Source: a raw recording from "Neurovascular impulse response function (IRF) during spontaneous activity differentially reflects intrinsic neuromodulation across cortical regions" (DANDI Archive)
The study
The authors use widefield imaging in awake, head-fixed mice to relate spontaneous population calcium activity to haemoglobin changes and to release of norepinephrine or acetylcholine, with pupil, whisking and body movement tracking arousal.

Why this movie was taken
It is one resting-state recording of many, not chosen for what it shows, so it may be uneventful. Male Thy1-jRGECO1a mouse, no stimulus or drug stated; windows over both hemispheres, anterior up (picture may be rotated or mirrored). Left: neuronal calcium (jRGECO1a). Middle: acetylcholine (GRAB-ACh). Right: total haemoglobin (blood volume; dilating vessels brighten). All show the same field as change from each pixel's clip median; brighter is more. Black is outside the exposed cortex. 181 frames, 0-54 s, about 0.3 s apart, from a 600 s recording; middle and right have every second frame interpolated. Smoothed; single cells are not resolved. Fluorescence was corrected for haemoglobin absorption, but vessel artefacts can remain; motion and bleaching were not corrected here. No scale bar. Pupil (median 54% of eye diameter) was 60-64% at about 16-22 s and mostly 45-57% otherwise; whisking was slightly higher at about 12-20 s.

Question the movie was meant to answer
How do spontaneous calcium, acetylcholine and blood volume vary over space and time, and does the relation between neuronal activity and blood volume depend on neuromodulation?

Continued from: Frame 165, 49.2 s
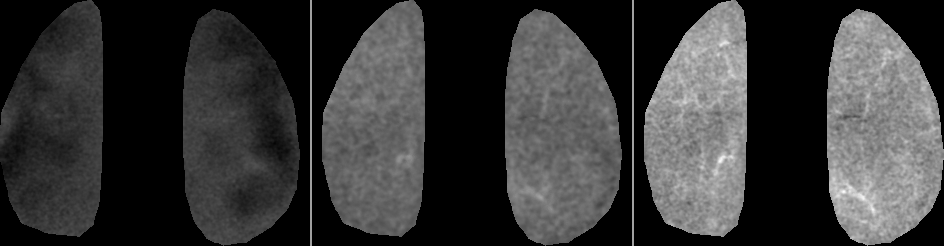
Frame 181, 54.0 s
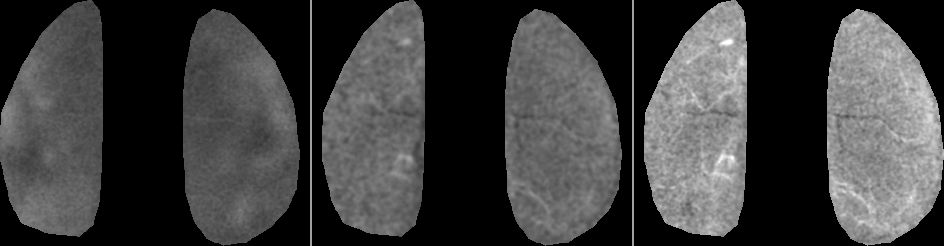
Excitatory cortex keeps alternating between multi-area bursts and broad upswings, while one vessel tree again loses blood despite that activity. Calcium rises broadly at 49.8 s, and by 50.1 s anterolateral, far-lateral and posterior-lateral foci span both hemispheres. By 50.7 s far-lateral cortex is silent again on both sides as two small posterior foci fire in one hemisphere. Rapid inhibition or shared loss of thalamic drive could end the burst. Broad rises return at 51.9 s and 53.7 s, higher on average than the 50.1 s activity, with a far-lateral focus between them at 52.2 s.

Instead of clear hyperaemia, the lengthwise tree that darkened at 21-22 and 43-44 s, and its surrounding tissue, lose blood from 50.4-50.7 s, deepest at 51.6 s, then refill by about 53 s. Posterior vessels and the opposite branches stay filled, favouring local constriction, perhaps vasomotion or noradrenergic, over uniform motion. GRAB-ACh copies the dark tree, so its dip cannot establish reduced release.

Across this clip, hyperaemia was strongest and best mapped during pupil dilation, but weaker rises also followed the central bursts near 26 and 33.5 s. One arousal episode suggests state dependence but cannot prove it.

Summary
Thalamocortical and corticocortical circuits drive pooled excitatory activity, basal forebrain axons release acetylcholine diffusely, and arterioles adjust blood volume more slowly. In this awake mouse, excitatory activity moved between central, lateral and posterior cortex within fractions of a second, often matched across hemispheres, probably through callosal or shared thalamic drive. GRAB-ACh changed more broadly, including an early rise at 1.8 s that faded by 4.2 s. It was raised throughout cortex from 13.8 to 18.6 s, as whisking picked up and the pupil dilated, even where blood volume was at or below its median. A strong central-medial burst began on both sides at 15.6 s, surged first in one hemisphere at 15.9 s, filled the other by 16.5 s and ended by 18.9 s. Vessels and tissue over it gained blood from 16.8 s, peaked near 18.0 s and returned near their median by 20.4 s, while anterior cortex held less blood than usual. GRAB-ACh was low by 20.7 s. Later central bursts (26.1, 33.3-33.6 s) were followed by smaller blood-volume rises, and an anterior silence (39.9 s) by a fall. One lengthwise vessel tree lost blood and refilled three times (near 21-22, 43-44 and 51-52 s).

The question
This movie answers it partly. Calcium is patchy and fast, acetylcholine broad, and blood volume diffuse or vessel-shaped. Blood volume follows calcium throughout, but unequally. Outside 13-22 s, local blood volume lags local calcium by about 0.6 s with a weak correlation (about 0.2); during the burst the lag is about 1.2 s and the correlation near 0.6. Coupling as in the rest of the clip would give the burst core about 1 uM; nearly 3 uM appeared, and anterior cortex lost blood where a gain was expected. State-dependent coupling is therefore plausible, but the burst was also the largest and longest, and hyperaemia can grow disproportionately when activity is sustained (PMC9780254). Acetylcholine was genuinely raised then, yet GRAB-ACh copied vessels elsewhere, norepinephrine is not shown, and motion remained. One arousal episode cannot establish dependence on neuromodulation.

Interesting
1. During the burst, anterior cortex, with the far-lateral cortex of one hemisphere, lost up to 1.3 uM of blood at 16.2-17.4 s although its calcium was raised 2-5%, while the core filled. Noradrenergic constriction, flow diversion or venous emptying could oppose dilation where activity is modest. I am confident of the opposite signs, less of the cause. Record norepinephrine in the same mouse, average many arousal events, and block alpha-adrenergic receptors.

2. Far-lateral bursts favour one hemisphere (42.6 s), then the other (47.1 s), then the first again (48.9 s), and the large burst peaks first on one side. Separate thalamic drive or one-sided whisker input could override callosal matching. The asymmetry is clear; its cause is not. Track whiskers on each side, then silence thalamus or callosum.

3. The same lengthwise tree in one hemisphere darkens for one to two seconds near 21.6, 43.8 and 51.6 s, with little relation to calcium, and it is largely separate from the branches that filled during the burst. Vasomotion or noradrenergic constriction could do this. My confidence is moderate that it is constriction, because the change has one polarity, recurs and takes tissue with it, but artery and vein are not distinguished. Register the images, measure diameter by two-photon microscopy, and record or block norepinephrine.

